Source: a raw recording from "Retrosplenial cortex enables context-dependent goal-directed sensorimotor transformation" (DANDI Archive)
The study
Thirsty head-fixed mice learn to lick for water within 1 s of a 3 ms single-whisker deflection, but only during one of two background noises, which alternate every 20 trials; licking after a 10 ms tone is always rewarded. The study asks how context changes the flow of cortical activity from sensation to movement.

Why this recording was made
It is one of many task sessions; others use calcium-insensitive controls or laser spots. Awake mouse RD049, left dorsal cortex, widefield through the cleared skull; single cells are not resolved. GCaMP6f in layer 2/3 excitatory neurons (line inferred): brighter means more population calcium, but blood volume also alters brightness. One dF/F panel, black -1.6% to white +4.7%, relative to each pixel's 25th percentile; no haemodynamic, motion or bleaching correction. Anterior right, lateral up, midline at the bottom; top right is outside the brain and can flicker with movement. 200 frames, 0.15 s apart (15 raw frames averaged), 0-29.85 s; 27.8 µm pixels, enlarged 2x. Brown noise (whisker not rewarded): whisker deflections at 2.9 s (first lick ~3.3 s) and 10.4 s (first lick ~10.7 s), no water; no-stimulus trial at 19.6 s, no lick response. Other movements are not listed.
Question for this recording: does cortical brightness change around these events, where and when?

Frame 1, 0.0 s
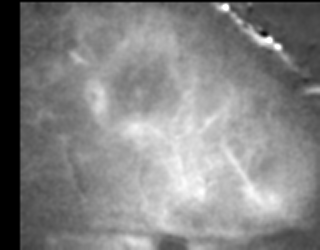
The left dorsal cortex is already active before any listed stimulus, and that activity is uneven. GCaMP6f in layer 2/3 excitatory neurons reports calcium entry that follows spiking, pooled over thousands of cells and their neuropil. From earlier mouse work, a whisker deflection reaches contralateral barrel cortex through brainstem and thalamus, then engages secondary somatosensory and whisker motor cortex within tens of milliseconds; licking recruits tongue-jaw motor and broader frontal areas. Here the whisker goes unrewarded under brown noise, so the test is whether its sensory response spreads forward and what accompanies the licks that still follow. With 0.15 s bins and slow indicator decay, the order of the fastest steps will blur.

Now, medial and frontal cortex sits well above its own low-activity baseline, brightest in patches near the midline, while a rounded posterolateral territory, probably within somatosensory cortex and perhaps including barrel cortex, is dimmer, and far posterior cortex is also lower. This could reflect spontaneous movement, arousal or preparatory activity in an awake mouse, but none is established by one frame. The sharp branching lines follow vessels, so blood volume or slight brain motion contributes to this pattern; the glinting lateral window edge is not neural.

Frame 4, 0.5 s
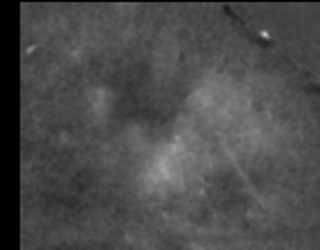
The activity seen at the start is ending: within about half a second, most of the dorsal cortex falls back toward its low baseline. The medial frontal patch collapses early. A medial central patch, probably limb or trunk sensorimotor cortex, holds up until about 0.3 s before it too fades. A weaker patch behind the dim posterolateral territory and a broad anterolateral frontal area also outlast their surroundings, so the decline is regional rather than a uniform loss of light.

This speed fits population spiking falling off while GCaMP6f calcium clears over a few hundred milliseconds; blood volume usually changes more slowly. The sharp vessel lines weaken along with the window-edge glint, so a small brain shift settling probably adds to the drop. The whisker deflection is still more than 2 s away, so a spontaneous movement or arousal bout ending is a reasonable guess. The cortex can therefore swing widely without any listed stimulus.

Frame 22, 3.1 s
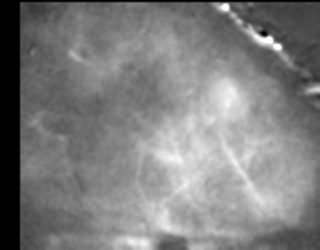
Before the whisker deflection, the cortex goes quiet and then reactivates on its own. By 0.9 s, population calcium in central and lateral sensorimotor cortex falls below baseline, and it stays low medially at 1.4 s. From 1.5 s a compact lateral patch, probably face somatosensory cortex, lights up and reaches the +4.7% limit at about 1.65 s, joined by a weaker frontal patch. Barrel cortex, expected just behind it, rises by at most about 1%, so whisker cortex is not the main source; a spontaneous facial movement or touch is a plausible guess. Activity then spreads, including to posterior cortex, and most of the hemisphere is elevated by 2.7 s.

The deflection at 2.9 s therefore lands on an already active cortex. At 3.1 s, just before the first detected lick, activity rises in an anterolateral focus already present at 2.7 s, and in medial central and frontal cortex, while posterior cortex dims. Barrel cortex changes by only a few tenths of a percent, so no separate response stands out. The focus may be orofacial sensorimotor cortex preparing or starting the lick, but sharpened vessels and the flaring window edge show movement, which inflates the rise.

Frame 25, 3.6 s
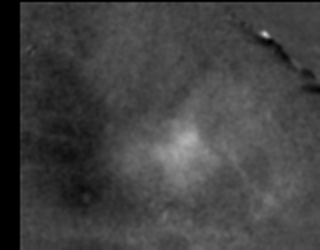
Activity falls back across most of the hemisphere around the first detected lick (~3.3 s), leaving one active territory. The anterolateral focus has already weakened by 3.3 s and is nearly gone by 3.6 s, while the medial central patch, probably limb or trunk sensorimotor cortex, stays about 2% above baseline. If the focus is orofacial motor cortex, its early peak fits lick preparation or initiation better than sustained licking, though later licks are not listed. The central patch also outlasted its surroundings at 0.5 s, so a limb or postural movement accompanying the lick is a plausible guess.

The spread of the decline fits spiking dropping while GCaMP6f calcium clears. Posterior cortex goes further, below baseline by 3.6 s, through reduced firing or, after more than a second of widespread activity, rising blood volume absorbing light. Fading vessels and a window edge turning from bright to dark show the brain shifting, so part of the fall is mechanical.

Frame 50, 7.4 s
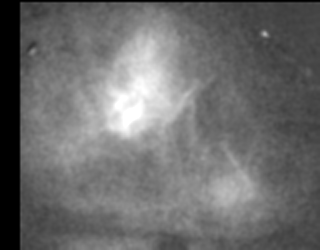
After the licking bout, the most active territories swing into a trough. By 4.2 s a band from the anterolateral focus to the medial central patch is far below baseline. Calcium clearance alone should stop near baseline, so reduced firing, delayed blood inflow absorbing light, or both are likely.

Without another listed stimulus, activity then returns. At 4.65-4.8 s lateral, probably face somatosensory, cortex lights up to over +4% with a weaker frontal patch, while barrel cortex reaches only about +1%; barrel cortex itself rises at 5.1 s. By 5.4 s most of the hemisphere is active while the flaring window edge shows movement. Activity falls by 6.2 s. At 6.45 s anterolateral, probably orofacial, cortex bursts to over +4% together with frontal cortex, and the frontal focus outlasts it at 6.8 s.

From 7.2 s a posterolateral burst centred close to barrel cortex passes the +4.7% display limit, and by 7.4 s a medial frontal patch near whisker motor cortex joins it. This pairing fits self-generated whisking or touch, though whiskers are not shown. It exceeds anything visible near the 2.9 s deflection, so barrel cortex, if this is it, can respond strongly here; spontaneous activity could mask a small evoked response.

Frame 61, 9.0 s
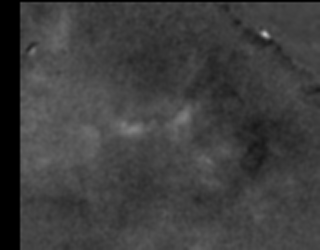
Activity moves rapidly between somatosensory and frontal territories, then collapses, with no listed stimulus. By 7.7 s the posterolateral burst is shrinking while a compact central focus, perhaps forelimb sensorimotor cortex, lights up. At 8.0 s anterolateral, probably orofacial, and frontal cortex are strongly active, as lateral posterolateral cortex dims and its medial part stays raised. The anterior activity is gone by 8.4 s, leaving that medial patch, at about the expected place of barrel cortex, near +3.4%; by 8.55 s the anterolateral focus returns alongside weaker frontal activity.

These reversals within 0.3 s suit brief firing bouts and GCaMP6f clearance better than blood flow alone. Successive whisker, forelimb or face movements could drive them, but none is shown. Because no lick is listed here, anterolateral activation alone cannot identify lick preparation.

At 9.0 s orofacial and frontal cortex drop by about 2% within 0.15 s, to near or below baseline, leaving two faint central patches. So abrupt a fall points to firing switching off, because blood inflow is slower; the darkened window edge suggests that some brain shift adds to it.

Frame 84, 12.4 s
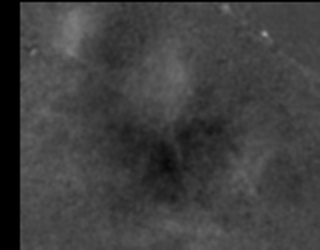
The second whisker deflection (10.4 s) is followed by opposite changes in whisker and orofacial cortex before the first lick (~10.7 s). Anterior cortex was already active: at 9.6 s a compact central focus, perhaps forelimb sensorimotor cortex, lights up with frontal cortex, and by 10.2-10.35 s activity spans anterolateral to frontal cortex, with a separate lateral, probably somatosensory, patch. At 10.5 s, in the first view wholly after the deflection, barrel and secondary whisker somatosensory territories brighten by about 1.3-1.6%, while tongue-jaw and anterolateral motor cortex fall by about 1.6-2.2%, to near baseline. Trained mice show such whisker excitation followed by orofacial suppression in a delayed-licking task (PMC8285666). The flaring window edge shows brain shift, which inflates the broad posterior and midline rise, but the flares at 3.1 and 5.3 s brought no such orofacial fall. A similar fall at 9.0 s lacked the whisker rise.

During licking, medial central cortex peaks near 10.8 s, perhaps with limb or postural movement. Orofacial cortex stays low and sits at the -1.6% limit from 11.1 to 11.7 s; its onset is too fast for blood inflow, so reduced firing probably starts it and blood may deepen it. Far posterolateral cortex briefly activates at 11.8 s. By 12.4 s the darkest region is medial central cortex, where delayed blood inflow after its own activity is more plausible.

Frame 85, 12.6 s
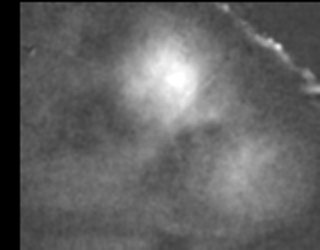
Somatosensory and frontal cortex now fire together in a burst that no listed stimulus explains, more than 2 s after the second deflection. A lateral territory, probably face somatosensory cortex, jumps from about +1% to the +4.7% limit in 0.15 s, while a frontal patch rises to about +2%. This speed points to near-synchronous layer 2/3 spiking and calcium entry, since blood volume changes more slowly. Barrel cortex reaches only about +0.8%, so the burst resembles those of 1.65 and 4.65 s rather than the barrel-centred one of 7.4 s; a self-generated facial movement or touch is a plausible guess. The flaring window edge shows movement, but the smooth, rounded focus does not look like brain shift alone.

Medial central cortex also climbs out of its trough to slightly above baseline. Blood leaving would probably take longer, so renewed firing is likely offsetting the dimming. The far posterolateral patch fades meanwhile, so the activation is regional.

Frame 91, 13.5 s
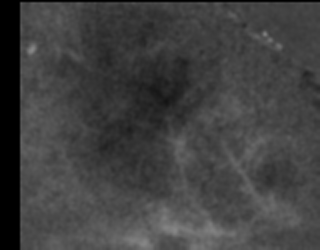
The burst passes from lateral somatosensory cortex to a compact medial central territory, then gives way to a trough. Lateral and frontal activity still rises at 12.8 s but drops sharply by 12.9 s. At 13.1 s the medial central focus passes the +4.7% limit, with a weaker far posterolateral patch, and it is nearly gone by 13.5 s. This is the site that outlasted its surroundings at 3.6 s, probably limb or trunk sensorimotor cortex. The 7.4 s burst was also followed by a central focus after a similar delay, but at a more lateral site, so the order recurs without one fixed route. That delay is long for direct cortical transmission, so successive movements, such as of the face and then a limb, are a plausible guess.

The lateral territory falls below baseline from about 13.4 s, only 0.6-0.8 s after its peak. The trough also reaches posteromedially into cortex that was only weakly active. Blood inflow spreading beyond the firing cells, reduced spiking, or both could explain it. Sharper vessels near the midline indicate some brain shift.

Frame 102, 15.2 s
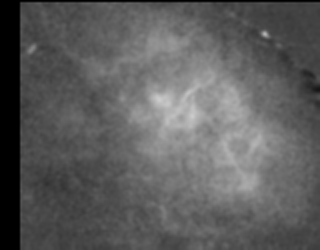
Lateral somatosensory cortex, probably its face region, fires in another strong burst with no listed stimulus, again paired with frontal cortex. At 13.8 s it lies in a trough, yet it reaches about +3% by 13.95 s and passes +4.7% by 14.1 s. A rise that large within about 0.3 s needs near-synchronous spiking, so the trough did not mark cortex unable to respond. Barrel cortex stays within a few tenths of a percent of baseline, so this is not a barrel-centred event. The darkness medial to the burst is still there at 14.1 s and fills in over the next second, as slow blood-volume recovery would, though returning firing could also contribute.

The sequel differs from 7.4 and 12.6 s. The lateral peak declines gradually, to about +3% at 14.4 s and +2% by 14.55 s, while frontal cortex stays active; instead of a compact central focus and a trough, moderate activity spreads through anterolateral and central cortex by 15.2 s. Continuing facial or body movement is a plausible guess. Lateral cortex stays above baseline a second after its peak, so an undershoot does not inevitably follow a burst; sustained firing may mask one. Sharp vessels show that some brain shift contributes.

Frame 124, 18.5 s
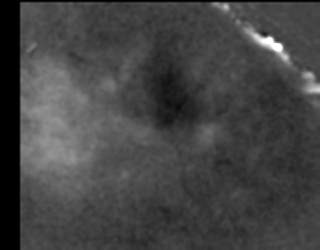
The hemisphere runs through a long unprompted bout of activity that hands off between territories, then falls mostly quiet about 1 s before the no-stimulus trial. Medial central cortex, probably limb or trunk sensorimotor, leads, touching the +4.7% limit at about 15.5 s and still prominent at 15.8 s. Anterolateral cortex and a small frontal focus are active at 16.2 s, and the frontal focus recurs in the same place at 16.8 and 17.9 s. At 17.0 s lateral somatosensory cortex lights up with medial frontal and posterior patches, and at 17.4 s the same lateral territory, extending centrally, bursts far past +4.7%, so spiking there is strong and near-synchronous. Continuous body, whisker or face movement could drive this, but none is shown.

By 18.5 s anterior activity has gone and a trough below baseline sits where that burst was, 1.1 s later. This local match favours delayed blood inflow, though reduced firing may add to it. The window edge stays bright from 15.5 s onward, so brain shift does not readily explain the final fall. Far posterior, probably visual, cortex remains 1-2% up, so the quieting is regional.

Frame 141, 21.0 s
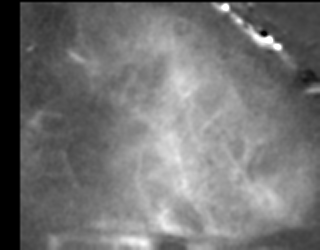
The no-stimulus trial passes without a cortical response, which fits the absence of licking. Beforehand, at 18.9 s, lateral-to-central, probably somatosensory, cortex overlapping the 18.5 s trough reactivates to about +2%, alongside a frontal focus. Both have largely faded by 19.4 s. After the trial begins (19.6 s), only weak central activity remains, and by 20.6 s most of the hemisphere is at or below baseline. The window edge is nearly constant until then, so these changes are unlikely to be brain shift.

The frontal focus and far posterior cortex already lie below baseline by 19.2 s, within about half a second of being active, which is early for blood inflow and suggests reduced firing; posterior cortex then sinks to about -1.3% at 20.1 s, where delayed blood inflow may add.

At 20.7 s, just beyond the 1 s response window, smooth lateral and frontal patches appear while the window edge is still unchanged, so this onset is probably neural. By 21.0 s central, lateral and frontal cortex reach roughly +2-3%, while far posterior cortex rises less. Movement-related firing is plausible, but sharp vessels, midline bands and an altered window edge show a large shift that inflates the later rise.

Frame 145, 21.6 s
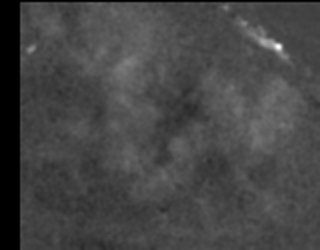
The brief, widespread activation after the no-stimulus trial ends within about 0.6 s, and its core now looks neural. By 21.1 s the sharp vessels and midline bands have largely gone, yet a smooth central focus, probably limb sensorimotor cortex, stays near +3%, with weaker lateral activity. Brain shift alone would not leave that pattern, so population firing, perhaps tied to a body movement, is likely. The medial frontal patch fades along with the vessels; it had begun before the shift, so the shift probably enlarged it rather than created it.

The activity then breaks into separate patches by 21.3 s and declines by region, as firing drops and GCaMP6f calcium clears. Anterolateral cortex outlasts most of its surroundings, staying weakly raised at 21.6 s. A strip between it and the central focus falls slightly below baseline only about 0.5 s after being active, as after the 12.6 s burst. That is early for delayed blood inflow alone, so reduced firing probably contributes.

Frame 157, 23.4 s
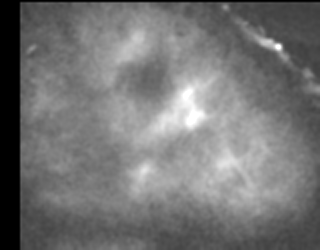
Somatosensory and frontal cortex enter another unprompted burst, nearly 4 s after the no-stimulus trial began. First, central and anterolateral cortex sink into a trough, near the -1.6% limit at 22.2 s. It follows the 21.0 s activity by about 1 s and has vessel-like dark branches, favouring delayed blood inflow, with reduced firing possibly adding.

While that trough persists, a lateral crescent, probably somatosensory and perhaps including barrel cortex, lights up by 22.2 s and peaks around 22.5 s with a medial frontal patch. Activity then spreads, and by 23.4 s a central territory, perhaps forelimb sensorimotor cortex, jumps past +4.7% inside the former trough, so population firing probably surged there. The crescent's former peak is now a dim island, still slightly above baseline.

The lateral-to-central order recurs, but over about 0.9 s rather than 0.3 s; this variable delay fits successive movements better than fixed cortical transmission. The window edge barely changes, though emerging vessels show some brain shift.

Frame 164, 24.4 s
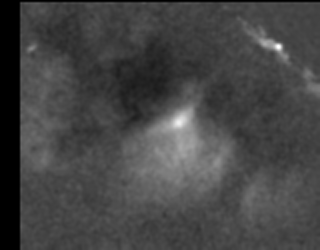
Activity hands off from central to anterolateral cortex and back within 1 s, with no listed stimulus or lick. The central burst has largely faded by 23.6 s, leaving vessel lines that show some brain shift, while medial central cortex, probably limb or trunk sensorimotor, stays raised. Anterolateral cortex lights up broadly at 23.7 s alongside frontal cortex, passes +4.7% over a wide area at 23.85 s and shrinks to a compact core at 24.0 s, then is near baseline by 24.3 s. Possible orofacial movement fits, but this strong activation again shows that the territory is not specific to a listed lick.

At 24.4 s a compact central focus, overlapping the edge of the 23.4 s burst, roughly doubles in brightness within 0.15 s, to above +3%, which points to near-synchronous spiking, perhaps with a repeated forelimb movement. The near-constant window edge argues against shift. Meanwhile the dim island, which the 23.85 s burst had briefly relit to about +2.5%, sinks below baseline and widens 0.6 s later. That is quick for blood drawn in by that burst, so inflow from the earlier crescent, reduced firing or both could explain it.

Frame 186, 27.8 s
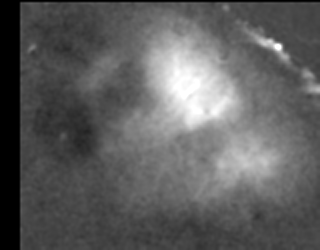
Cortex passes through a chain of troughs broken by brief activity, then fires in another large unprompted burst, 8 s after the no-stimulus trial began. Anterolateral cortex dips by 24.75 s and again nears the -1.6% limit at 25.1-25.2 s, about 1.2 s after its 23.85 s peak; with vessel-like dark branches, this favours delayed blood inflow, though reduced firing may add. Weak central and anterolateral activity returns at 25.35-25.5 s, while lateral cortex including the barrel region sinks to about -1.5% by 25.8 s. A small lateral focus, probably somatosensory, then flashes to about +3% at 26.25 s, and by 26.7 s most of the hemisphere is near or below baseline.

At 27.2 s a lateral, probably somatosensory, strip lights up with weaker medial central and posterior patches. It passes +4.7% at 27.6 s with a frontal patch, and by 27.8 s activity has expanded forward and medially, still past that limit, into cortex that was below baseline. Tongue-jaw somatosensory cortex reaches about +4.5% but barrel cortex only +0.4%, so a facial rather than whisker movement is the better guess. The window edge barely changes, so brain shift is unlikely to explain this. Posterior cortex meanwhile drops below baseline within 0.6 s, early for blood inflow alone, so reduced firing probably contributes.

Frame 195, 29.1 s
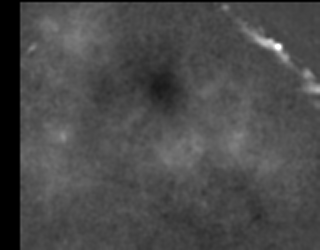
Somatosensory and frontal cortex fire again before falling quiet. The 27.8 s burst drops to roughly +1-2% in 0.15 s, fast even for GCaMP6f clearance, so another dimming influence may add to reduced firing. Anterolateral, probably orofacial, and frontal cortex rebound to about +2-3% at 28.05 s, so the bout is interrupted rather than over. After broader central activity at 28.2-28.4 s, a narrower lateral focus flares at 28.5 s with frontal cortex. By 28.65 s activity is strongest in anterolateral and frontal cortex, and it fades there by 29.1 s. Activity thus again leaves lateral cortex, but goes forward into probable tongue-jaw territory rather than to a central focus; successive facial movements are a plausible guess, though none is shown.

The lateral focus falls below baseline by 28.8 s, leaving a compact trough at 29.1 s. It darkens only 0.3 s after its own peak but 1 s after the earlier burst there, so blood drawn in by that burst may be unmasked as calcium clears; reduced firing could add to it. Posterior cortex recovers to slightly above baseline. The stable window edge argues against a large brain shift.

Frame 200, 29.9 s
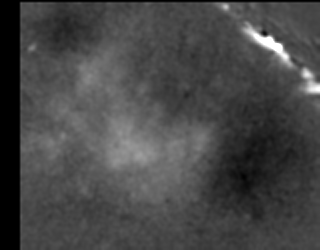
Central cortex activates once more without a listed stimulus while frontal cortex sinks into a trough. Activity fades by 29.3 s, then an oblique territory from the barrel region to medial central cortex, probably limb or trunk sensorimotor, begins to rise weakly at 29.4 s, reaches roughly +2.5% at 29.55-29.7 s and is already declining at 29.9 s. Most of the rise coincides with the window-edge flare at 29.55 s, so a movement-related firing burst is plausible, with brain shift inflating it.

Anterior cortex darkens steadily, to about -1.2% some 1.2 s after its 28.7 s activity, which favours delayed blood inflow, though reduced firing may add. Far posterolateral cortex also drops below baseline, while the lateral trough refills.

Overall, brightness changes around both whisker deflections, but differently. The first lands on active cortex and shows no separate barrel response. The second is followed at 10.5 s, before the lick, by a rise in whisker cortex and an abrupt fall in orofacial cortex, a likely stimulus-linked response that coincides with brain movement. The other rises begin beforehand or resemble unprompted bursts. Many aligned trials would be needed to confirm the response and to separate it from licking.

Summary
Layer 2/3 excitatory neurons across left dorsal cortex fire in brief regional bouts, which GCaMP6f reports as rises lasting a few hundred milliseconds. Cortex was already active at 0.0 s, quietened by about 0.9 s, and reactivated from 1.5 s, before the first whisker deflection. Around the first lick, anterolateral and then medial central cortex were active (2.7-3.6 s), followed by a trough at 4.2 s. After the second deflection, whisker somatosensory cortex rose while orofacial cortex fell abruptly (10.5 s); medial central cortex peaked near 10.8 s as orofacial cortex sank further.

The strongest bursts had no listed cause. Lateral, probably face somatosensory, cortex reached +4.7% at 1.65, 12.6, 14.1, 17.4 and 27.6 s, a barrel-centred burst did so at 7.2-7.5 s, anterolateral cortex at 8.0 and 23.85 s, and central or medial central cortex at 13.1, 15.5 and 23.4 s. The no-stimulus trial (19.6 s) stayed quiet until a partly mechanical rise from 20.7 s. Self-generated movement probably drives much of this, but none was measured. Blood and brain shift also shape the brightness: in calcium-insensitive mice of the same study, midline brightening accompanies licking, and in one of them a deep trough follows about 2 s later.

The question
Yes, in part. Brightness changes around both whisker trials. After the first deflection (2.9 s), barrel cortex changes by only a few tenths of a percent; anterolateral activity that began beforehand lasts until the lick, and medial central cortex outlasts it at 3.6 s. After the second (10.4 s), whisker S1 and S2 rise by about 1.3-1.6% while tongue-jaw and anterolateral motor cortex fall by about 1.6-2.2%, 0.1-0.25 s after the deflection and before the lick. After the no-stimulus trial, no rise appears within the 1 s response window.

The 10.5 s change is probably stimulus-linked, because it is the only moment in the recording with rises that large in whisker cortex and falls that large in orofacial cortex together. It is one event and coincides with brain movement, so lick preparation or other movement could contribute. Medial central rises cannot be assigned to whisker or lick. Two whisker trials in one context cannot test context dependence.

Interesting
1. Whisker and orofacial cortex change in opposite directions just after the second deflection (10.5 s). Trained mice in a delayed-licking task show whisker excitation, then orofacial suppression that helps withhold licking (PMC8285666); here the mouse licked anyway. In another mouse of this dataset the two largest such shifts also follow its two deflections. I am fairly sure of the change, less of its cause. Many aligned trials, split by licking, would test it.

2. Lateral, probably face, somatosensory cortex repeatedly activates with frontal cortex without a listed stimulus (1.65, 4.65, 12.6, 14.1, 27.6 s), and barrel cortex joins such pairings only sometimes (7.4, 22.5 s). Activity then often moves on after 0.15-0.9 s, to central (7.7, 23.4 s), medial central (13.1 s) or anterolateral cortex (28.65 s). The changing route and delay fit successive face, whisker and limb movements better than fixed transmission, but cause and exact areas are guesses. Movement tracking and sensory mapping would test them.

3. Some troughs appear where cortex was active about 1 s earlier (18.5, 25.2 s), suggesting local blood inflow, but others begin within 0.15-0.8 s (9.0, 10.5, 13.4, 21.6 s), suggesting reduced firing as well. I am fairly sure of the timing and unsure of the mix. Simultaneous reflectance imaging and electrical recording would resolve it.

